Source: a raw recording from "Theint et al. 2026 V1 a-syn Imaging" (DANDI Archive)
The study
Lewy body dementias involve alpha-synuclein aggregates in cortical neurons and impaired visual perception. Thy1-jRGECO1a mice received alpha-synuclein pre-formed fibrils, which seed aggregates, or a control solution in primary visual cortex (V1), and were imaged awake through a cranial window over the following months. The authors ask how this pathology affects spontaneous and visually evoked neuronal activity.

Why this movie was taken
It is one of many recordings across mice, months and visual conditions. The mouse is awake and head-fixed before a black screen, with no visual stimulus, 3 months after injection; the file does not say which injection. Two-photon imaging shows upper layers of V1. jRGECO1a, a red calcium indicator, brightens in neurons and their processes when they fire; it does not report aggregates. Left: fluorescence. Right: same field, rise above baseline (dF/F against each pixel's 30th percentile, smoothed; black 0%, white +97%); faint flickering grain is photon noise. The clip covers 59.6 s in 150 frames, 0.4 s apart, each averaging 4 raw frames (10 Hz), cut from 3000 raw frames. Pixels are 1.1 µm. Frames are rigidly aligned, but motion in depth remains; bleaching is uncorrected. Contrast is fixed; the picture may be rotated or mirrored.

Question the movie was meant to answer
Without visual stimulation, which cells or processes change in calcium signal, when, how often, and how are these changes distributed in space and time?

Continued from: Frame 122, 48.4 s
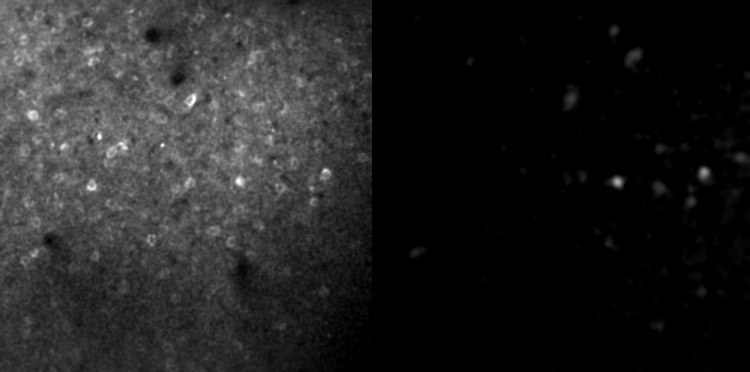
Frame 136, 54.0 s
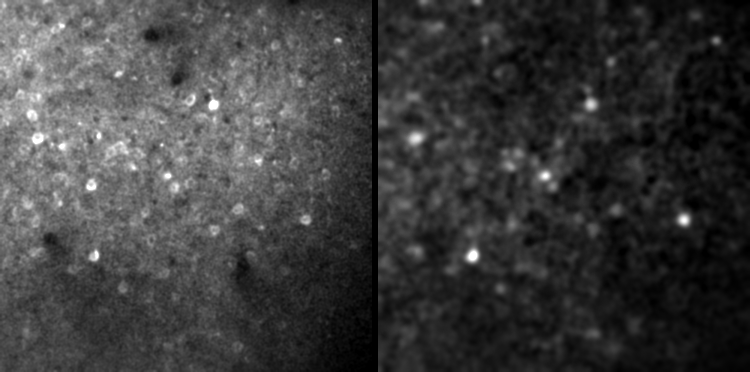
V1 passes activity through small, changing sets of neurons, falls almost silent at 53.2 s, then shows one of its broadest rises at 54.0 s. The 48.0 s burst has cleared by 49.2 s, when a different soma on the dim flank is the strongest. A lower central neuron rises at 50.4 s, peaks at 50.8 s and decays while its ring persists, favouring real spiking. At 51.2 s a soma toward the upper edge brightens with a thin streak trailing from it, probably a calcium-loaded dendrite. A soma beside one lower vessel shadow flares at 51.6 s and another, far apart, joins at 52.0 s, but their outlines are gone by 53.2 s, so focus contributed.

Two touching central neurons are already up at 53.6 s. At 54.0 s at least five widely separated neurons are strongly raised above lifted neuropil, strongest along the brighter flank. One edge cell was already weakly up at 51.6–52.0 s. The soma bright below the upper vessels is a neighbour of the repeatedly bursting neuron, which stays a dim ring. The ring pattern shifts between 53.2 and 54.0 s, as it did at 25.6 s when that same neighbour flared, so depth motion probably reveals some of these cells. Shared, perhaps movement-linked input could also recruit them.

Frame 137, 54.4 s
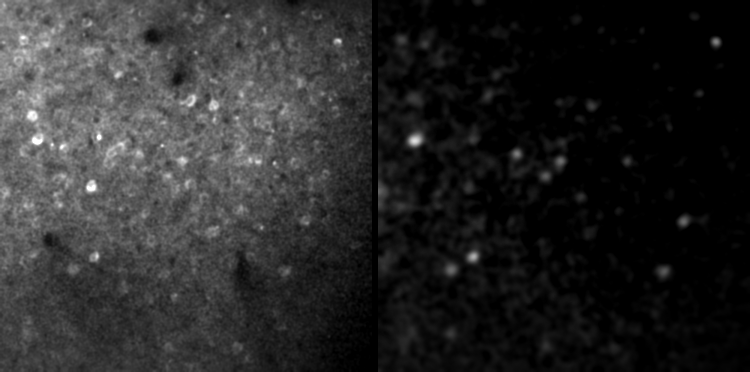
V1's broad rise breaks up within 0.4 s, leaving one edge neuron as the strongest signal. That neuron stays high in place, probably through continued spiking. The soma below the upper vessels falls close to baseline but remains visible as a hollow ring beside its repeatedly bursting neighbour. The cell near the lower vessel shadow toward the bright edge and the dim-flank soma also fade in place without vanishing. The plane that shifted by 54.0 s has not moved back, so these falls favour real firing at 54.0 s, with calcium now clearing.

The central group changes membership: its brightest cell drops sharply as weaker rises appear close by. Two other somata newly appear, one near each lower vessel shadow, so they may have entered focus.

The neuropil falls to baseline or below over most of the field, keeping a faint lift toward the bright edge. Because the plane is still displaced and the indicator decays quickly, a brief shared input that has ended explains this better than another depth shift.

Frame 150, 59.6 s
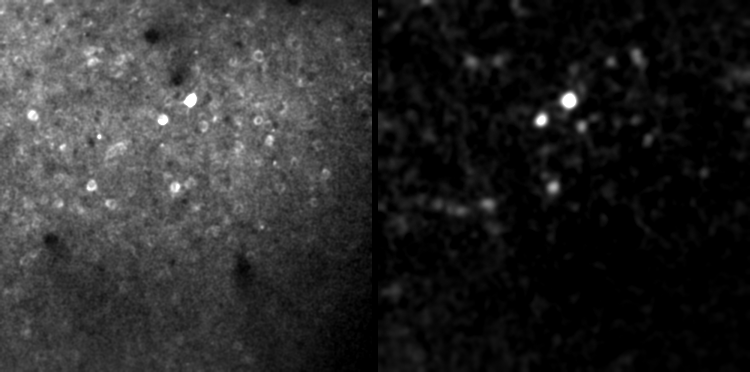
V1 ends the recording with firing that moves between central neurons. The edge neuron strong at 54.4 s is near baseline by 55.2 s, so any continued spiking was short. A central soma fires strongly at 55.6 s and fades through 56.0 s as the neuropil lifts. The ring pattern departs furthest from its usual state at 56.0 s, so that lift may partly be depth motion.

At 56.8 s a lower central neuron fires strongly with its touching companion, the same pair that was up at 53.6–54.0 s. It stays strong through 57.6 s, decays by 58.8 s with its ring in place, then rises again. The companion has faded by 57.6 s. Cells toward the dim flank are up at 57.6–58.0 s and fade in place.

At 58.8 s the repeatedly bursting neuron below the upper vessels fires again, although the neuropil is nearly empty, so it needs no visible field-wide drive. At 59.2 s thin processes radiate from it, probably calcium-loaded dendrites, and a neighbour about 40 µm away, already a faint ring, joins; both stay bright at 59.6 s. Shared local input is possible. A faint beaded chain near the bright flank at 59.6 s may be a dendrite or adjoining cells. This pattern alone cannot be tied to alpha-synuclein.

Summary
Pyramidal neurons in this awake V1 fire sparsely without visual stimulation. Spikes admit calcium, jRGECO1a brightens, and most signals fade within about a second as calcium is cleared. Small, changing groups are active between near-silent lulls (10.8, 26.8, 45.2 and 53.2 s). A neuron below the upper vessel shadows fires in place at 12.0–13.6, 24.4–26.0, 34.8–36.4 (two peaks), 39.6, 48.0 and 58.8–59.6 s. Another lights up with processes on both sides at 20.0–20.4 and 28.8 s. Single neurons elsewhere peak at 2, 27.2–27.6, 30.4, 34.0 and 42.8 s. Widely spaced groups rise at 48.0 and 54.0 s and largely break up within 0.4 s. The focal plane shifts abruptly at 5.2, 16.8, 23.2, 25.6, 31.6 and 53.6–54.0 s and relaxes over about 1–5 s, so many apparent recruitments at those times are partly cells entering focus. The neuropil, pooled dendrites and axons, rises and falls within seconds.

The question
The movie answers partly. Signals change mainly in scattered somata, occasionally with probable dendrites (20.0–20.4, 25.2, 28.8, 48.0, 51.2 and 59.2 s), and in diffuse neuropil. Most neurons with secure events show one or a few per minute; the neuron below the upper vessels shows at least six bouts. Strong events often involve separated cells, and no single wave crosses the field. Local groups appear at 17.2, 25.6 and 59.2–59.6 s; the first two coincide with or follow plane shifts, and the last does not. Events at 13.2, 34.0, 35.2–36.4, 42.8 and 59.2 s are the most convincing, because visible rings brighten in place. Groups at the abrupt shifts are least secure: one soma flares strongly only then, and two dim-flank cells light in the same order after 25.6 and 31.6 s. Reliable rates, synchrony and any alpha-synuclein effect cannot be read from this recording, because focus varies and the injection is unknown.

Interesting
1. One neuron dominates strong firing, at irregular intervals of about 1–12 s, and fires at 58.8 s with almost empty neuropil. Its signal does not follow the plane shifts. It could be intrinsically excitable or receive privileged local input. I am confident of repeated firing, but not of the cause. Longer recordings across sessions, targeted patch recording and later aggregate staining would test this.

2. Neuropil lifts at several plane shifts (16.8, 25.6, 31.6 and 54.0 s) but can collapse while the plane is still displaced (18.4 and 54.4 s), so defocus alone does not explain it. A steadier recording from another mouse shows neuropil swings of similar size. Movement-linked input is possible, yet in other V1 work excitatory layer 2/3 neurons hardly respond to running in darkness (PMC5030095). Confidence is low. Pupil and locomotion tracking, a structural second label and volumetric imaging would separate these causes.

3. Several neurons and tiny puncta remain bright with little dF/F change. The neurons may have high expression or resting calcium; the puncta may be lysosomal indicator, known from other jRGECO1a work (PMC4846379), or autofluorescent lipofuscin. The persistence is clear, but its cause is a guess. Spectral imaging, lysosomal staining and lifetime calcium measurements would help.

